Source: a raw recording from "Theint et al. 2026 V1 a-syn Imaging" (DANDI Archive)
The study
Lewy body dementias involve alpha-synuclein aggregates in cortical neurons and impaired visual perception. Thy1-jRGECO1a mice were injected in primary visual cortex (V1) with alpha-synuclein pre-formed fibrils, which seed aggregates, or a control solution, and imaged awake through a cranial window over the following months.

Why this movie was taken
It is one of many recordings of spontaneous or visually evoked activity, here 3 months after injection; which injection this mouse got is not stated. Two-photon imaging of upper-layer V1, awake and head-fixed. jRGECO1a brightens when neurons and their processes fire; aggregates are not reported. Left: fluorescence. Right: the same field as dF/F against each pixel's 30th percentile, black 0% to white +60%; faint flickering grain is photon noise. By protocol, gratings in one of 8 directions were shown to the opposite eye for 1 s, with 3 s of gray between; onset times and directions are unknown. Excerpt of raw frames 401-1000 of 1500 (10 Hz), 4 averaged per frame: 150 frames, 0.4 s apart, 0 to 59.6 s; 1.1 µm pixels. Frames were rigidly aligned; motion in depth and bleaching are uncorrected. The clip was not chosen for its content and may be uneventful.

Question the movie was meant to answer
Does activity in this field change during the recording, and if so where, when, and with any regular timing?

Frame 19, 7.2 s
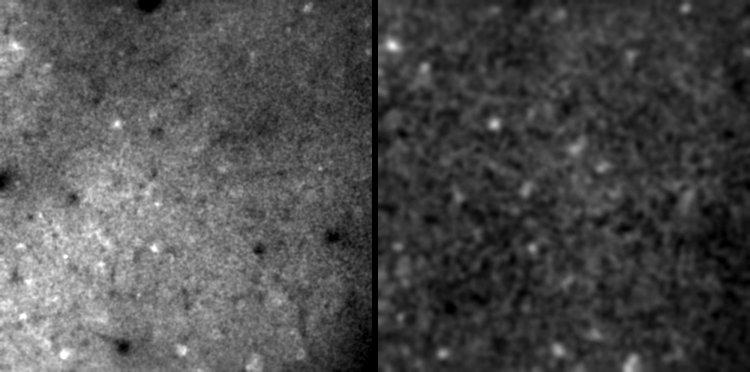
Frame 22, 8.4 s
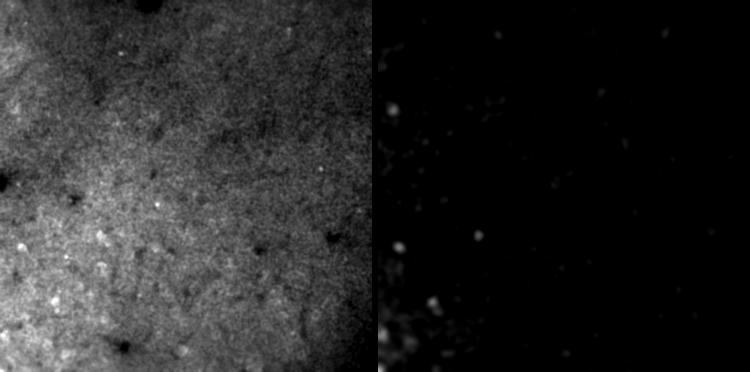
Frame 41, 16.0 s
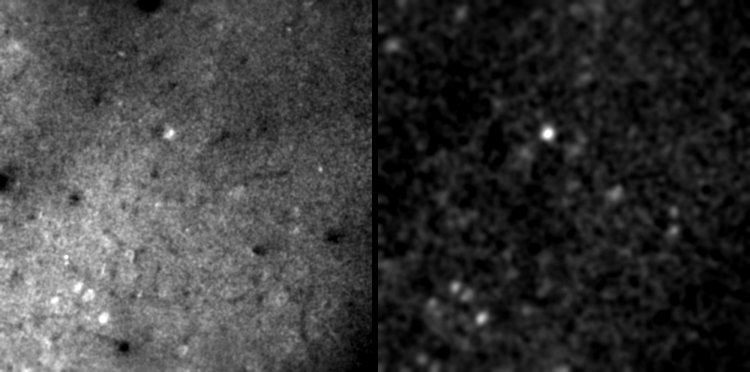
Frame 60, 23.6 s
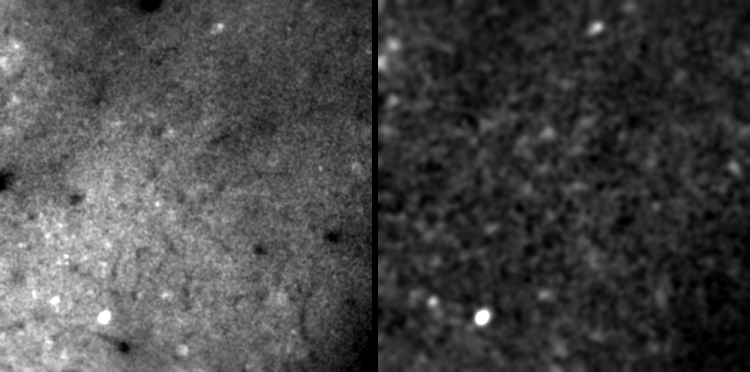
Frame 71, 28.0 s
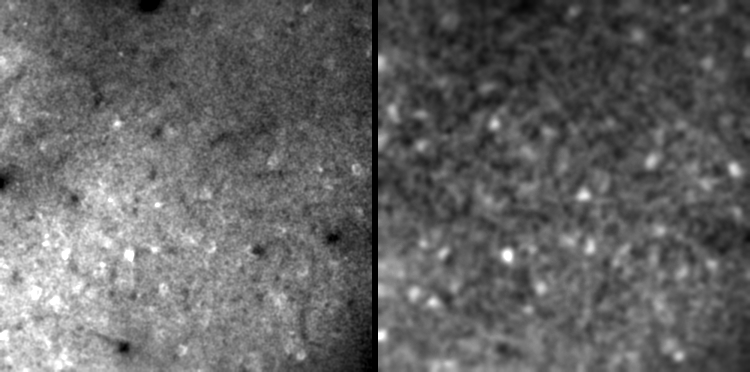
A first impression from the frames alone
A neuron that fires mostly in the gray gap, out of phase with the 4 s beat. By eye, the same spot is active at 6.8, 7.2, 13.6, 22.0, 30.4 and 38.8 s and is bright in the fluorescence panel at 6.8 and 30.4 s. Taking 3.6 s plus multiples of 4 s as the main response, most of these times fall 2.0 to 3.6 s later, when the neuropil is low or only starting to rise. 6.8 and 38.8 s are 32 s apart, and 6.8, 22.0, 30.4 and 38.8 s are near multiples of 8 s. A second soma to its left shares several events (13.6, 18.4 and 22.0 s). The notes describe cells that answer the grating but no cell that prefers the interval. It could be released from surround suppression, give a late offset response, anticipate a predictable stimulus, or be spontaneous. Anticipation would be the most interesting and is the least supported.

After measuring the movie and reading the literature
A visual neuron that fires between the pictures
In a mouse shown moving stripes about every four seconds, one visual-cortex neuron fired in roughly half of 15 cycles, and its seven detected bursts all came in the part of the cycle inferred to be blank gray screen, six of them starting in the same 0.4-second slot.

Visual cortex should answer the grating and be quieter in the gray gap. The first reader saw one compact neuron that seemed to do the opposite. The timing is confirmed; the cause is not tested. There is no stimulus log, no behaviour record and no changed interval, and only 600 of 1500 raw frames are available.

Against its surroundings the cell brightens in seven of 15 cycles, by 18-59%. Six of seven onsets fall in the same 0.4 s slot. The 4 s fold is strong (p = 2e-5, about 0.004 after correction), agrees between halves (r = 0.90) and is absent at six other periods. A weaker test using event times alone gives 0.055 after correction. Neuropil subtraction and in-plane motion do not explain it. Averaging limits timing to 0.4 s but cannot create the locking. Two listed times, 13.6 and 20.4 s, belong mainly to other cells, and the surrounding signal was not always low.

Is it really the gray screen? If eight directions repeat in order, the set of active cells should recur after 32 s at the grating's phase. It does in 5 of 5 grating movies and not in the spontaneous one. Here this recurrence falls at 3.2-4.4 s of the cycle, with the main response; the cell fires earlier, at 2.0-2.8 s, where recurrence is absent. A neighbouring grating cell repeats at 32 s (r = 0.92); this one does not (r = -0.17), though on only seven pairs. Cells grouped by phase behave likewise in all five movies, but window and groups share data.

Gray-phase cells exceed random areas in three of four other grating movies (4/204, 3/195, 17/225, the last less certain) but not in 324 (2/190 against 1/200). Few are as tightly timed: one here, two in 309, one in 242, by a criterion set afterwards. The alternate-trial pattern is not special.

The best account is a delayed offset or rebound response, about 50%. The field rises slightly at this phase, but the cell's strength does not follow the preceding field response. It starts about 1.8 s after the inferred end of the grating, late for release from suppression. An unlogged event or reversed grating labels (17%) and anticipation or elapsed-time coding (10%) stay open.

Gray-responsive and ramping V1 cells are in print (PMC10849505), as are delayed peaks (PMC7973048) and late reactivation (PMC4537103). What is left is one well-timed case in a longer gap. The source paper could not be opened, and the injection is unknown, so nothing follows about alpha-synuclein. The full 10 Hz recording, the log, and jittered or omitted gratings would decide.

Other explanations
1) Unlogged event at t mod 4 = 2 s (screen change, sound), or reversed labels (A answers grating onset, the main group its end): about 17%. For: six of seven onsets in one bin. Against: direction-specific repeats sit at the main phase, not A's; an offset response could also carry direction, so this is not decisive.
2) Anticipation or elapsed-time coding: about 10%. For: starts about 1.2 s before the inferred next grating, no direction repeat. Against: abrupt transient, not a ramp; untestable with fixed intervals.
3) Release from surround or contrast suppression: about 10%. Against: should come early in the gap and persist; A waits about 1.8 s.
4) Running, pupil or eye movements locked to the cycle: about 6%; no behaviour record to test.
5) Chance selection: about 4%. Against: fold p = 2e-5, 0.004 corrected. For: the event-only test is 0.055 corrected.
6) Neuropil subtraction or other processing artefact: about 3%. Against: +13% with no subtraction. For: 40 of 200 random areas here had a fold p < 0.01, 18 of them late, though none passed the event criterion (gray-phase 0/200).

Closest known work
Nearest: PMC10849505 (opened, passages). Mouse V1 L2/3 two-photon, passive grating sequences: 'gray responsive' cells, one group about 300 ms into an 0.8 s gray gap and one ramping to its end; the ramp looks anticipatory but is present at baseline. Left as new: a transient about 1.8 s into an inferred 3 s gap, after single gratings, in one cell with tight timing.
PMC7973048 (opened, passages). V1 units with sustained or delayed-peak activity after unrewarded cues; in pseudo-conditioning 23 of 170 persistent responses were delayed peaks. Same: delayed transient peak. Differs: spiking, conditioning design.
PMC4537103 (opened, passages). Awake V1: a brief grating flash evokes an early and a late response, the late depolarization peaking about 0.4-2.0 s and lasting about 2 s. Same: late activation. Differs: same cells reactivated, orientation-selective; A has no early response and no detected direction repeat.
PMC5519560 (not opened; abstract opening): neuropil responds reliably to gratings.

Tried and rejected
Not runnable: stimulus log, full 10 Hz trace, behaviour, jittered or omitted gratings.
Motion in plane (shift <= 0.4 px) and additive light leak: rejected. Neuropil artefact: survives coefficients 0-1; random areas give 0/200 gray-phase cells here. Wrong period: none of six others.
Special alternate-trial firing: dropped; locked cells have a median lag-1 r of -0.23 and C has -0.57.
Widespread gray cells: narrowed; 324 shows no excess over random areas (2/190 vs 1/200), and most gray-phase cells lack A's tight onset.
Alignment to the field peak: replaced, since in 242 the field peak is not the direction window.
Direction tuning of A: no 32 s repeat, but only 7 pairs.
B as a partner: rho 0.44, p = 0.10.
Dependence on preceding or next field response or C: all p >= 0.17.

